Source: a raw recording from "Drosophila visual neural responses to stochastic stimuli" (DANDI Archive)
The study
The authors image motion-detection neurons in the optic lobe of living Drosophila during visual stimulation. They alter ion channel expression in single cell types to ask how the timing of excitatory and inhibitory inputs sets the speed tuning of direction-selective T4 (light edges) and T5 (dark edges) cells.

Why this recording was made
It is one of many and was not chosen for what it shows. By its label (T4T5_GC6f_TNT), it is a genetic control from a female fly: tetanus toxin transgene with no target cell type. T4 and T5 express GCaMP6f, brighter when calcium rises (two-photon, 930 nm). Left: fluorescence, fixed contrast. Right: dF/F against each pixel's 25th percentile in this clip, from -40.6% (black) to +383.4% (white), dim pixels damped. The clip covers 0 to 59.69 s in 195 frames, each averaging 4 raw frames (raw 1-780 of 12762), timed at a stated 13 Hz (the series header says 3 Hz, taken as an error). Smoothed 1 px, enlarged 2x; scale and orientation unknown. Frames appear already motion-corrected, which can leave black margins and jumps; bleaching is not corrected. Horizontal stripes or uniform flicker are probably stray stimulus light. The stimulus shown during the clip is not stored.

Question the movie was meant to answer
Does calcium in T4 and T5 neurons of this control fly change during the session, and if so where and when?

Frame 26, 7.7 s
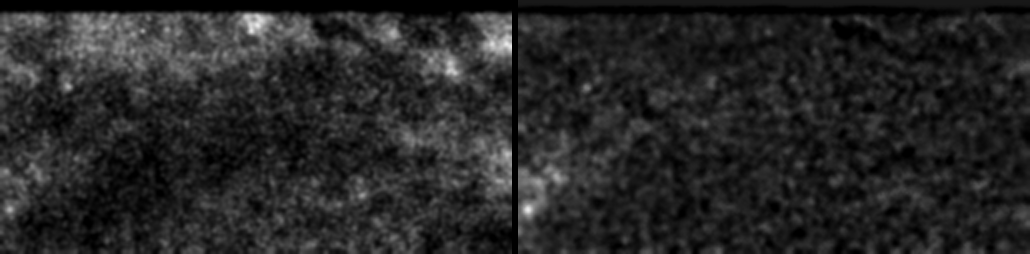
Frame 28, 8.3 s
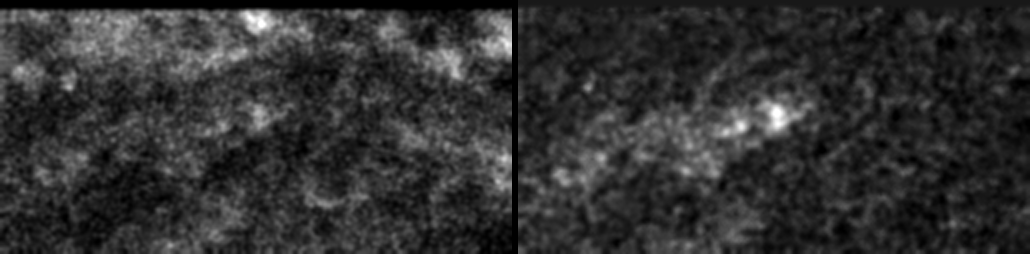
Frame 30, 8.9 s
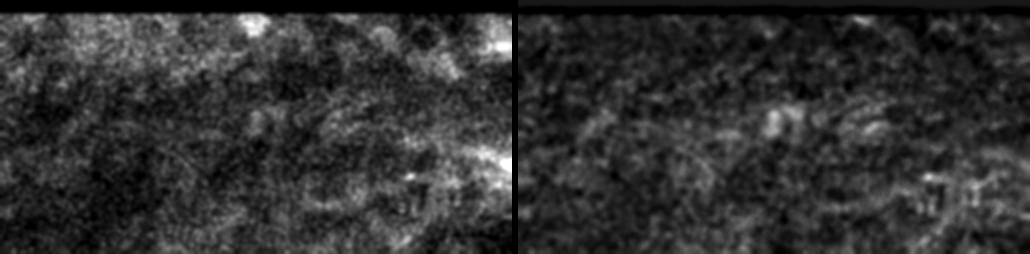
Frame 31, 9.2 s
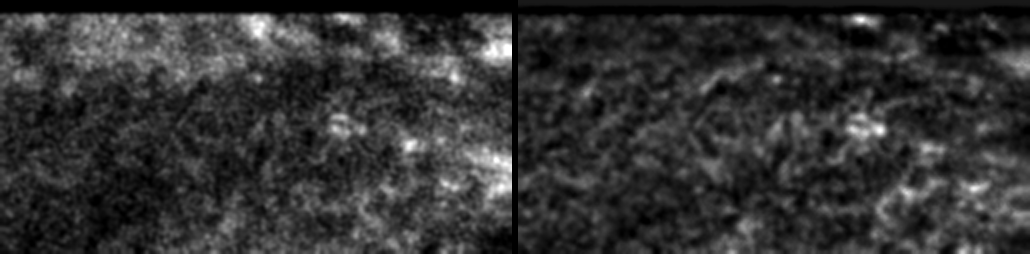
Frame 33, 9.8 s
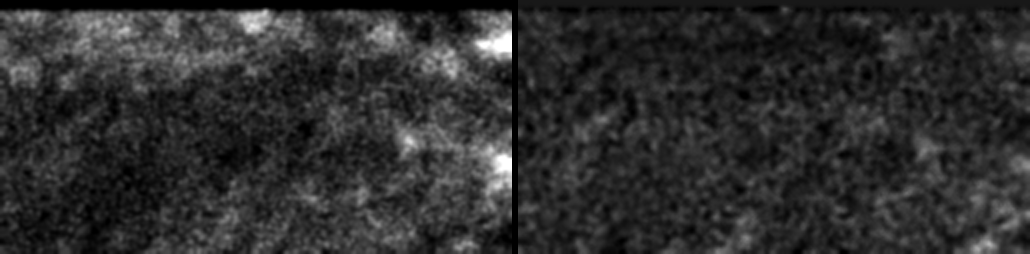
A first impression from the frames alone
Small local rises, as well as the large episodes, seem to repeat at the same place about 25 s later. The notes link only the three large episodes by a 24-26 s interval. The minor events appear to pair with the same lag. The large episodes start at 7.4, 32.0 and 57.2 s (24.6 and 25.2 s apart). The isolated side-edge bouton rises at 22.2 and 46.8 s (24.6 s). The field-edge cluster rises at 13.5 and 39.1 s (25.6 s). The far neurite peaks at 9.5, 33.8 and 59.1-59.4 s. Each site would then have its own phase in one repeated cycle, as expected if different stimulus epochs (directions or polarities) drive different T4/T5 groups. This would promote weak events that look spontaneous (39.1 and 46.8 s) to probable stimulus responses. The pairing is post hoc, several events are weak and the stimulus is not stored. The cycle is an inference.

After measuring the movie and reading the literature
Fly motion-cell flashes mostly follow a shared stimulus
In one control fly the large flashes of motion-detecting cells recur about 25 seconds apart because the screen probably brightened and darkened on a schedule seen in all six recordings checked, but whether the weak local flashes repeat with it could not be shown from two cycles.

The decisive test, folding the full recording on the stimulus log, cannot be run: the clip holds two cycles and no log. Within it, the claim that weak local events recur every 25 s narrowly fails a chance test (bouton p 0.08, cluster p 0.067).

T4 and T5 cells signal moving light and dark edges. The events the first reader listed are real at 4 of 4 sites. The strip peaks at 8.3, 32.3 and 58.5 s, the neurite at 9.5, 33.8 and 59.4 s, the side-edge bouton at 22.8 and 46.8 s, and the field-edge cluster at 13.5 and 39.1 s. But 0 of 2 minor sites has a single phase. Both also respond during the large sweeps, and 5 of 9 events outside the sweeps have no partner 25 s away. With the sweeps masked, the field as a whole has no 25 s peak.

The other movies supply a clock. In 6 of 6 flies, diffuse background rises at about 8-14 s, falls at 21-26 s, rises at 32-38 s, falls at 45-50 s and rises again from 56 s, with a broad best lag of 24.6 s. It is mostly additive, as stray screen light would be, though not uniform in one movie. Local activity in light ramps exceeds that in the bright hold in 6 of 6 movies. Dark ramps are clearly active in 3 of the 5 other movies; in this one, whole-field dark-ramp activity is no higher than the held-out false rate.

So the large episodes and the neurite are very probably driven by light-going sweeps. The bouton's peaks at 22.8 and 46.8 s fall in both dark ramps, which suggests a dark-edge response, but the enrichment is weak (p 0.046, uncorrected) and the site also answers light sweeps. The cluster's 39.1 s event comes about 1 s after the ramp ends and stays uncertain. Moving edges, their directions and T4 or T5 identity are inferred, not seen. Light ramps differ in shape, and one fly shows a clear wave reversal, so a 25 s 'repeat' may be a different direction.

Frame averaging cannot make a 25 s lag. The dF/F display does turn stray light into false plateaus, and the short excerpt limits power.

The source paper could not be opened. The nearest paper opened, PMC13211874, says its T4/T5 recordings always began with ON and OFF edges in four directions. Nothing biological is left as new.

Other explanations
1. One exact 25 s cycle, one phase per site (reader's version). For: lag maxima 24.6 and 25.5 s. Against: p 0.08 and 0.067, 5 of 9 masked events unpaired, 0 of 2 minor sites single-phase, ramp shapes differ. Likelihood 0.1.
2. Chance pairing of spontaneous or movement-linked events. For: two cycles, post hoc choice, pairing not significant, bouton events in the static bright hold. Against: 0 events over z 4 at either minor site in the 3 dark holds (these frames also set the threshold, so this is partly circular); bouton map match 0.83. Likelihood 0.25 for the bouton pair, 0.4 for the cluster's 39.1 s event.
3. Stray light, shift or focus. For: it makes the uniform plateaus, and the bouton is at the border. Against: uniform part subtracted; events are local. Likelihood 0.95 for plateaus, 0.05-0.1 for local events.
4. Processing of the raw data. Averaging 4 frames (0.31 s) blurs peak times and cannot create a 25 s lag. The excerpt limits the test to two cycles. The 25th-percentile baseline turns stray light into apparent dF/F plateaus in the right panel; measurements here used the left panel. Single-plane imaging allows overlapping T4 and T5 processes in one ROI.
5. Endogenous 25 s rhythm. Against: 6 of 6 flies share the clock. Below 0.01.

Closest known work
Nearest opened: PMC13211874 (passages). Its T4/T5 recordings 'always started by showing ON and OFF edges moving into four directions of motion used for the automated ROI selection', at 20 deg/s, GCaMP6f. Same: indicator, cells, likely kind of opening stimulus. Differs: other study and dataset; it does not report stray light or site recurrence. Left as new: nothing biological, only the reading of this archive clip's schedule from stray light.
PMC5047565 (passages): T4/T5 terminals form direction maps in the lobula plate. Same: motion activates local regions. Differs: gratings, GCaMP5, no lag analysis.
PMC8371135 (passages): T5 ON/OFF receptive field; background only.
PMC5582866 (not opened; abstract): T4 responds to ON and T5 to OFF motion, four subtypes each.

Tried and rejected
Masked whole-field autocorrelation: no 25 s peak. Full-pattern lag peaks near 24 s appear in main and 3 of 5 others (rec_15982699, rec_15982306, rec_15983402) but not in rec_15982908 (20.9 s, r 0.05) or rec_15982315 (23.1 s, r 0.03). First background estimate in main was contaminated by calcium and gave offsets of -0.9 to -2.5 s against other movies; replaced in a check. Wave direction in main's dark ramps was uninformative (0.04, 0.21). The 'dark hold is nearly silent' count from a check was partly circular; held-out false rates are 0-0.16% in main and up to 0.65% elsewhere, so my first version overstated it. I also first called dark-ramp activity clear in 4 of 5 other movies; it is 3 of 5. Predicted events at 64-82 s are outside the clip.

